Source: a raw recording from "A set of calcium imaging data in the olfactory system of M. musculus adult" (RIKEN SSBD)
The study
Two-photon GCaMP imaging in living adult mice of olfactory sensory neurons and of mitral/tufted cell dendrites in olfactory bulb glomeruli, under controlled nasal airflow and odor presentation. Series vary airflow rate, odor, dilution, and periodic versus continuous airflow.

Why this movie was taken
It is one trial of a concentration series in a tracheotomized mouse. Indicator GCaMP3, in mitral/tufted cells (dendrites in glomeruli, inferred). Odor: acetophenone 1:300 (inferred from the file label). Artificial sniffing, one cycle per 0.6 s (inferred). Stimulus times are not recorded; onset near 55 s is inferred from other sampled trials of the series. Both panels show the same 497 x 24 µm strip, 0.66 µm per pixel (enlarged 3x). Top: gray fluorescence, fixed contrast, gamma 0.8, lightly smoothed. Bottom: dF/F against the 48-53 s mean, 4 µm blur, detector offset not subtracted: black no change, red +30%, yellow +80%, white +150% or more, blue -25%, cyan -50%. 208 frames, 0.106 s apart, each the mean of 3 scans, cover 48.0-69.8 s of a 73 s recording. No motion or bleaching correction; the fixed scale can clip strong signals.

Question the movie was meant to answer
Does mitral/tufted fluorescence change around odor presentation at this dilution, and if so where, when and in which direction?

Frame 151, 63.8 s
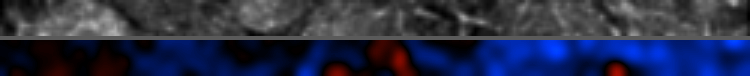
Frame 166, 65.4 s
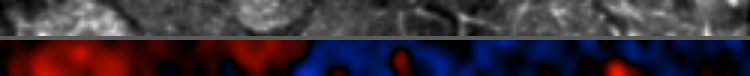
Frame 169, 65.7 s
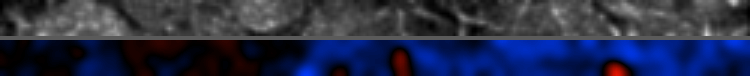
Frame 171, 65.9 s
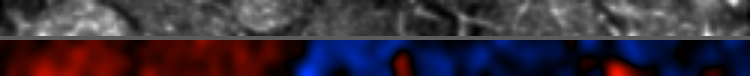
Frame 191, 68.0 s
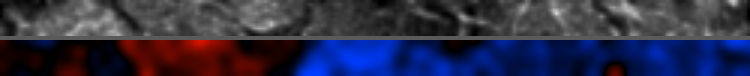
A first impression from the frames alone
Strongest odor responder falls below its pre-odor level and keeps sinking. Frames: after the largest excitation (about +65 to +80%), calcium passes below baseline after about 64 s, deepens from about -12% to about -20% by 68 s, and almost loses its sniff pulses, while the neighbouring round glomerulus cycles above baseline across a sharp border. Slow clearance cannot carry a signal below baseline. Inference: adapted sensory axons, lasting presynaptic or local inhibition, or after-hyperpolarization could remove airflow drive from the channel just used. The continued deepening after odor would be unusual for simple recovery from adaptation. Local focus change or blood absorption remains possible.

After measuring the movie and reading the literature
Strong odor responder goes quiet after odor
In one recording from a mouse's smell center, the most strongly odor-excited of four excited patches sank below its starting brightness and lost nearly all of its airflow rhythm until the recording excerpt ended, while two nearby patches kept their full rhythm; the cause is untested.

This is one trial in one animal, with no repeat, no recorded stimulus times and no readable source paper. Any cause is inferred.

Before odor, most of this strip pulses with the 0.6 s artificial sniff, so baseline already contains airflow-driven activity. Losing that drive must push fluorescence below 'baseline'.

The first reader's observation holds. The strongest responder (columns 320-390) averages +53% during odor, crosses baseline near 64 s and reaches -19% at 68-69.9 s. Its pulses shrink from 14% to 1.0% peak-to-peak, against pre-odor scatter of 0.8%. The grey panel shows it in 8 of 8 sub-blocks. Of three excited territories with a measurable pre-odor rhythm, this one is silenced, the adjoining one has 0.41 of its pulse and the third 0.80. Two non-excited glomeruli, including the round neighbour, have full pulses; a third region, suppressed during odor, stays slightly low with 0.70-0.80. So full silence is 1 of 3, and mild depression is not limited to excited tissue.

Dimming is unlikely. Absorption, bleaching or defocus would keep pulses near 14% of fluorescence, but they fall to 1.2%. Shifts are at most half a pixel and the dark gap beside the glomerulus hardly changes. Averaging, blur and excerpting could not silence one region alone, though the excerpt's end hides recovery.

'Keeps sinking' is better described as levelling off. One exponential (tau 2.2 s) runs to about -22%, near the level of odor-suppressed glomeruli. Remaining pulses stay in proportion to height above that floor (0.34-0.38; 0.40 during odor, 0.66 before). I read the sinking as the tail of the odor response on a floor without airflow drive, at about 55%.

Several results weaken this. Tail plus building inhibition fits almost as well (BIC 183.5 versus 179.5), and a residual slope is poorly constrained. Odor-pulse phase drifts during the odor and continues to earlier values afterwards, so the phase split could hide up to half a normal airflow pulse in the first post-odor window. Absence of airflow-timed pulses is firm only for about 66-70 s (at most 0.12 of normal).

Adapted sensory neurons are a reasonable cause: odor adaptation has been assigned to the periphery, and mitral/tufted suppression usually accompanies reduced glutamate. Yet this glomerulus's odor response did not decline during odor, and inhibition confined to the glomerulus would look the same.

Inverted post-odor activity in mouse mitral/tufted glomeruli, with acetophenone among the odors, is published (PMC13066794). What remains is one example of a lost airflow rhythm within it. Sister dilutions, repeats, axonal calcium or glutamate imaging and a minute of recording after odor would decide it.

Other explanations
1. Inhibition confined to the glomerulus (presynaptic GABA-B/dopamine, or postsynaptic), constant or building: about 35%. Fits sharp border, lost tone and lost pulses; building form fits almost as well. Not separable from adaptation by output imaging.
2. Mitral/tufted after-hyperpolarization: about 10%. Would be expected to wane, but no recovery by 69.8 s; longer recording needed.
3. Focus, drift or blood absorption as main cause: under 4%. Multiplicative dimming would keep pulses near 14% of F, but they fall to 1.2%. Shifts are at most 0.5 px on a 0.5 px grid and shared by distant parts of the strip; an imposed 2 px shift was detected; the dark gap beside A changes -5%. Pattern correlation in A does drop to about 0.89, as expected from changed activity, but a small local focus change is not ruled out.
4. Bleaching: under 2%. Pre-odor drift only -0.14 to -0.24%/s; L and round end above baseline.
5. Indicator nonlinearity: partial contributor. At -19 to -20%, L and round during odor still have 3.6-4.6% pulses, A has 1.0%.
6. Lateral inhibition from other glomeruli: about 8%. L and round recover by 62-63 s. Against dismissing it: R, suppressed not excited, stays at -6 to -10% with pulses at 0.70-0.80 of normal, so some post-odor depression is not specific to excited territory.
7. Projection, averaging or excerpting: 3-scan averaging still gives 5.6 frames per sniff and treats all regions alike. The 4 um blur softens borders but the grey panel repeats the loss in 8 of 8 blocks. Excerpting (ends 69.8 of 73 s) hides any recovery. The 48-53 s baseline contains sniff activity, which is why lost drive reads as negative. None could create silence in A alone.

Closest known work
Nearest: PMC13066794 (opened): mitral/tufted glomerular dendrites, GCaMP6f, awake mice, 5 s odors including acetophenone; ON and OFF patterns anticorrelated, odor-specific OFF activity lasting seconds. Same: excited tissue goes down and suppressed tissue up after odor. Differs: natural breathing and population vectors. Left as new: loss of the sniff rhythm in a single glomerulus under artificial airflow, one case.
PMC4585128 (opened): 30 s odor lowers later odor responses for minutes, assigned to the periphery. Differs: tests odor responses, not airflow drive.
PMC8059884 (opened): suppressed mitral/tufted calcium usually accompanies reduced glutamate input. Differs: analysis window ends 0.5 s after odor.
PMC7378796 (opened): sniff-locking in OSNs and M/T cells. Differs: passages read have no post-odor loss.
PMC13116878 (opened): basal glomerular activity depends partly on airflow and OSN firing. Differs: passages read have no post-odor silencing.
PMC8369031 (opened): review of OSN and M/T adaptation. PMC3610170 (opened): M/T sniff-locked responses that habituate during odor; passages read have no below-baseline result.
Only passages around search words were read in most of these papers.

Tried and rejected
Movement, bleaching and dimming as main causes. A model with tail decay fixed at 0.9 s (as in A2) plus building inhibition fits worse (BIC 194.9 versus 179.5), but A's own tail constant is unknown; freed, the gap is 4. Adding a linear slope to the floor gains nothing (-0.18 +-1.42%/s), but leaves the floor loosely fixed (-20 +-12), so slow continued sinking is not excluded. The correlation of odor excitation with final level (rho -0.77) is not evidence: about four territories. The phase split is not meaningful in L, round or R (near-parallel references). The injection check is linear by construction and shows only what size could hide. Correction: I earlier said B regained 1.2 times its airflow pulse; that is an oblique-basis coefficient, its actual pulse size is 0.80-0.86. I also said neighbours recovered at once; this holds for L and round, not R. Checks failed on code errors, rerun as 17 and 18.

